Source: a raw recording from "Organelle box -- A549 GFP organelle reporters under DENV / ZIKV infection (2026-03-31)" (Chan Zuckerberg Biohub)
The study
Live A549 human lung adenocarcinoma cells, each well carrying one GFP-tagged organelle marker, were imaged in 3D every 6 h on a spinning-disk confocal, in two uninfected wells, one dengue well and one Zika well. The collection allows organelles to be compared across these conditions; this field was not chosen for what it shows.

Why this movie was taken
It is one of 9 dengue fields (well C1) with this marker; Zika and uninfected fields share its layout and fixed contrast. Left: GFP-SEC61B, marking endoplasmic reticulum, as a maximum projection that may not span the cells' whole depth (gamma 0.7; brightest parts can saturate). Right: label-free phase, one plane, reconstructed from brightfield. 0.352 µm per pixel. Four frames, at 0, 6, 12 and 18 h after the first frame; filming began a few hours after virus was added, exact delay and dose not given. No channel reports which cells are infected. Cells can move, divide or detach unseen between frames. Bleaching, drift and focus are uncorrected, and fields of one well may overlap and are not independent replicates.

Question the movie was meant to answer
In a well given dengue virus, do the distribution and brightness of the endoplasmic reticulum marker, or the shape and number of cells, change over 18 h, and does any change differ from uninfected wells?

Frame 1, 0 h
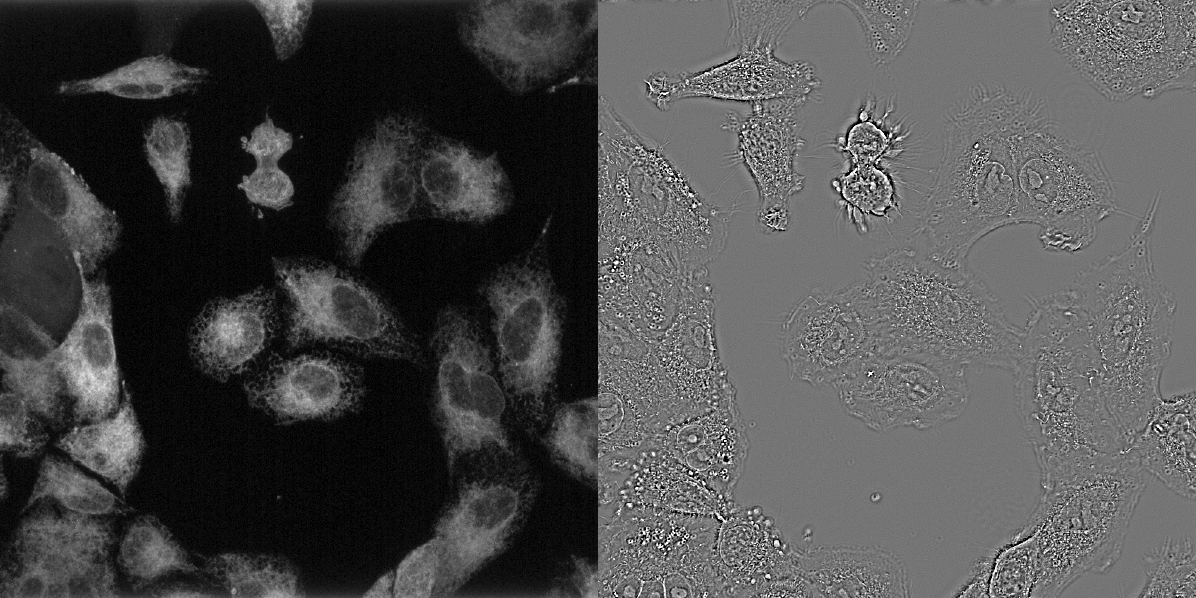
These A549 lung epithelial cells each carry one continuous ER, running from the nuclear envelope through dense perinuclear membranes to a network of thin tubules at the periphery. SEC61B is a tail-anchored subunit of the Sec61 translocon, the channel that passes new secretory and membrane proteins into the ER, so its GFP tag outlines this membrane. Dengue depends on the same organelle: in other work, its polyprotein is made at ER ribosomes, and viral proteins then bend the membrane into replication pockets, often gathered beside the nucleus. The experiment asks whether such remodelling, or cell loss, becomes visible over 18 h.

At this point, a few hours after virus addition, the ER looks ordinarily organised. The three cells in the central clearing show nuclear rims and open peripheral meshwork, and one has denser ER beside its nucleus, which could simply be the thick, membrane-rich cell centre and does not identify infection. Marker level varies between cells, with one at the left margin very dim, probably reflecting uneven expression. The culture is subconfluent and proliferating: a rounded pair joined at a narrow waist is in cytokinesis, both daughters having inherited ER, while fine fibres still tether them to the substrate. Most other cells are flat and well spread.

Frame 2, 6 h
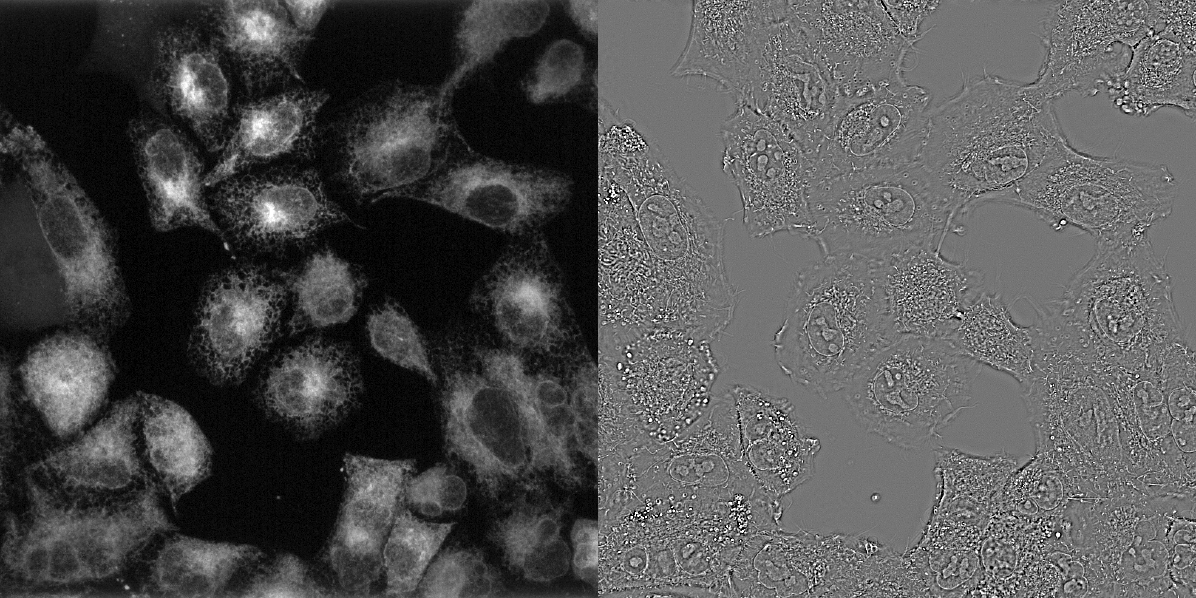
Several cells have gathered ER into a compact mass beside the nucleus. It is clearest in four cells above the central clearing, where SEC61B at one side of the nucleus is more than twice the level around it. Peripheral tubules remain connected and open, so the ER has become more polarised without visibly fragmenting. Two of the four lie where the dividing pair was and are probably its respread daughters; the other two lie where spindle-shaped cells were, so recent division may not explain all of them. Dengue replication membranes could produce such a mass, but so could ordinary gathering of ER at the cell centre. Uninfected fields at this time show broader juxtanuclear caps and hardly any focus this compact, yet another dengue field has none either, so infection remains a guess for these few cells.

The culture is still growing, and more cells occupy the clearing. Where one broad central cell lay, two compact, thick cells touch at a dense dot, possibly a midbody remnant, so they are probably its daughters, though migration is possible. At the lower left, one thick, rounded cell has diffuse, bright ER and refractile vesicles at its edge, suggesting retraction, stress or approaching division; widespread cell loss is not evident.

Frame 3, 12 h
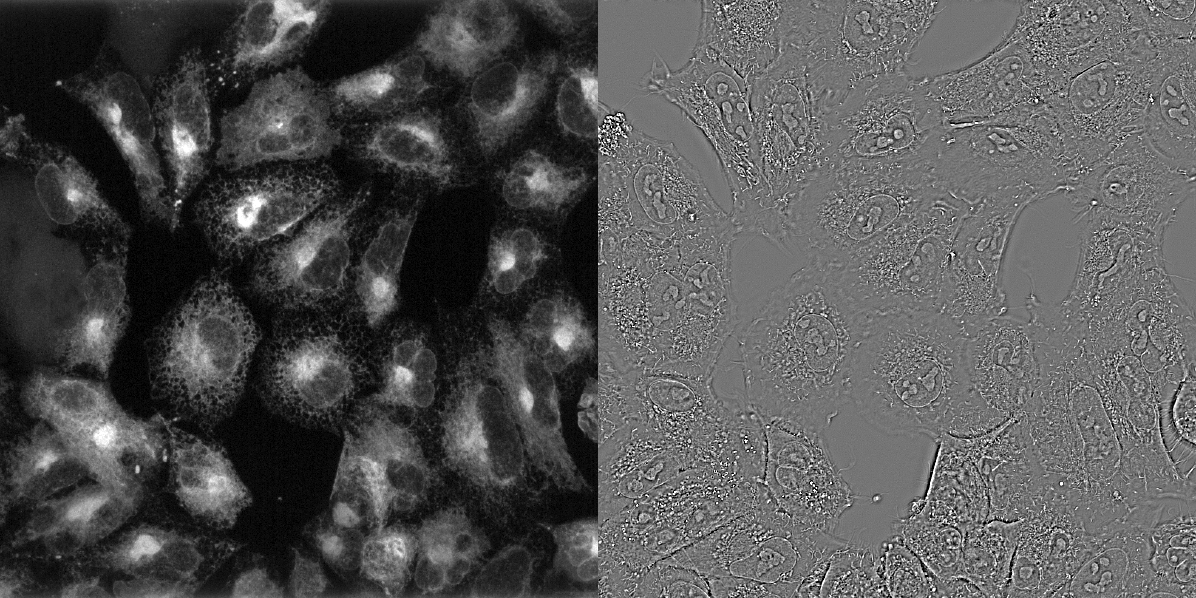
Perinuclear ER gathering has spread from a few cells to many across the field and become more sharply focused. SEC61B now forms a compact bright mass against one side of the nucleus: about 25 such foci stand out where four did at 6 h, covering roughly five times the area. In one upper-central cell it is a curved, nearly ring-like body at the display's limit. Peripheral tubules stay open and connected, so membrane is probably being concentrated or newly made locally rather than the whole network collapsing.

Recent division explains this poorly now that so many flat interphase cells share it, and crowding or culture age does too, because uninfected fields as crowded as this one show no such foci. Dengue replication membranes become the leading guess: in other work, flaviviruses draw ER clusters together into a perinuclear compartment (PMC10754076), and perinuclear ER brightens in dengue-infected but not mock-infected cells (PMC9640912). Not every cell takes part; one large central cell retains only broad, diffuse dense ER. Several nuclei beside the masses are lobed, but lobed nuclei are also common in uninfected wells, so the mass need not have shaped them.

The monolayer has filled much of its gaps without obvious cell loss, and a cell at the right edge has rounded up on straight retraction fibres with its ER in coarse patches, probably in division. The thick lower-left cell is no longer rounded there; it may have respread, divided or left.

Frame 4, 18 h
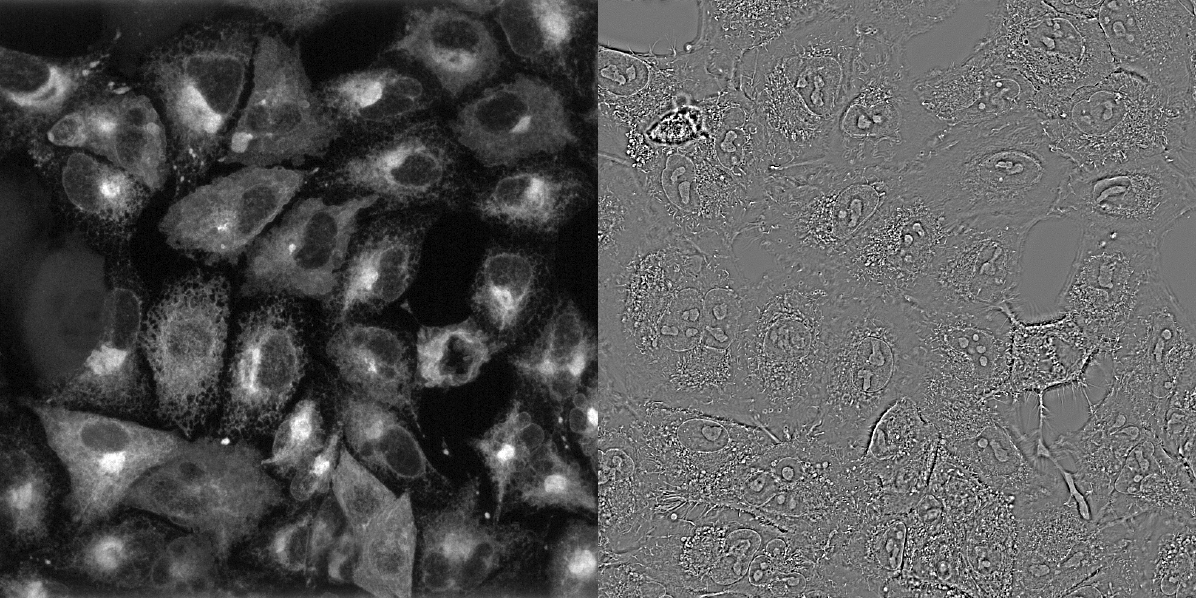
ER organisation has diverged between cells, and some have moved on from the juxtanuclear mass to a second state. Many keep a compact SEC61B mass, now bar-shaped beside one central nucleus and hollow in a cell bordering the right-hand gap, with meshwork still open around it. Two upper-central cells, recognisable by place and by the pattern of their nucleoli, had open meshwork and a bright mass at 12 h, one of them the ring-like body. They now carry smooth, even signal reaching a ragged edge, with only a small bright focus and a faint nuclear rim. Roughly outlined, each holds nearly the same total SEC61B signal as before, so the marker was redistributed rather than lost. The signal stays dimmer over the nucleus, which argues against freely diffusing GFP; the ER may have spread into sheets or packed tubules too fine to resolve, or the protein may have left its usual membranes. Several lower cells look similarly smooth, but their history is not traced. Steady growth of replication membranes therefore does not describe every cell.

Right of centre, a cell has contracted onto branched retraction fibres, its ER surrounding a dark, ragged centre without a smooth nuclear rim. This is probably mitotic entry, with ER excluded from the chromosomes, though injury is possible. At the upper left, a shrunken, optically dense body, not seen there at 12 h, lies against flat cells and may be a dying cell or its remains. The layer remains crowded, without widespread loss. Uninfected fields of this age lack the masses, but with no infection marker, dengue cannot be assigned to any one cell.

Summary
SEC61B belongs to the channel through which new secretory and membrane proteins enter the ER; dengue is known to make its polyprotein and build replication compartments on this membrane. At 0 h most A549 cells held a continuous ER, with a nuclear rim, a denser cell centre and open peripheral tubules. By 6 h a few cells had gathered ER beside the nucleus, and by 12 h many had a compact, bright mass there, while the surrounding meshwork stayed connected. ER was therefore concentrated or newly made locally, without general fragmentation. By 18 h cells had diverged: many kept the mass, while two that can be followed had turned from meshwork plus mass to smooth, even signal with a small focus, at nearly unchanged total signal. Meanwhile the culture grew: a pair in cytokinesis at 0 h had probably respread by 6 h, and cells progressively filled the gaps. At 18 h one cell had contracted, probably entering mitosis, and one shrunken body suggested an isolated death. Uninfected fields grew similarly but did not form the masses, so replication membranes are the leading explanation; infection itself is not reported.

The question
Largely yes for ER distribution. Compact juxtanuclear foci, more than about twice the local ER signal, numbered about 1, 4, 25 and 32 at 0, 6, 12 and 18 h. Three uninfected fields from two wells had none or one at every time, including one that became equally crowded; another dengue field had 0, 0, 33 and 25, and a Zika field 1, 6, 15 and 13. Brightness rose only locally: mean SEC61B signal over the cell-covered area stayed level (0.170 to 0.168 of full scale), while it fell slightly in the uninfected fields. Saturation is confined to a few mass cores, though projection and thickness still limit claims about total marker. Growth did not visibly differ: cells covered 42% of the field at 0 h and 75% at 18 h, against 34–49% and 65–78% in uninfected fields. Most cells stayed flat, with isolated rounding and no widespread loss. With one dengue well and no infection marker, the difference fits infection but cannot exclude an effect of that well.

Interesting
1. Two neighbouring cells passed from open meshwork with a bright mass at 12 h to smooth signal with a small focus at 18 h. A cell in another dengue field also went from meshwork to smooth signal. Confidence in the change is high; its cause is unclear: sheet formation, unresolved dense tubules or mislocalised marker. Some uninfected cells look fairly even too, but there this change was not seen. Frequent high-resolution z-stacks with a luminal ER marker and viral staining would test this.

2. Some 12–18 h masses look hollow, ring-like or bar-shaped. They could be replication compartments, which gather perinuclear ER in other work (PMC10754076), ER around the Golgi, or stress whorls, which can contain Sec61 (PMC8026990). Organised smooth ER driven by the tagged protein alone is less likely, since uninfected cells carrying the same marker lack the masses. Confidence in the shape is moderate, in identity low. Correlative electron microscopy with dengue NS3 or double-stranded RNA staining would separate these.

3. Several nuclei beside masses are lobed, some clover-like. Lobed nuclei are also common in uninfected wells from 0 h, so this is probably a trait of the cell line, with the mass occupying an existing hollow. A DNA dye and frequent imaging would show whether any nucleus indents after its mass forms.

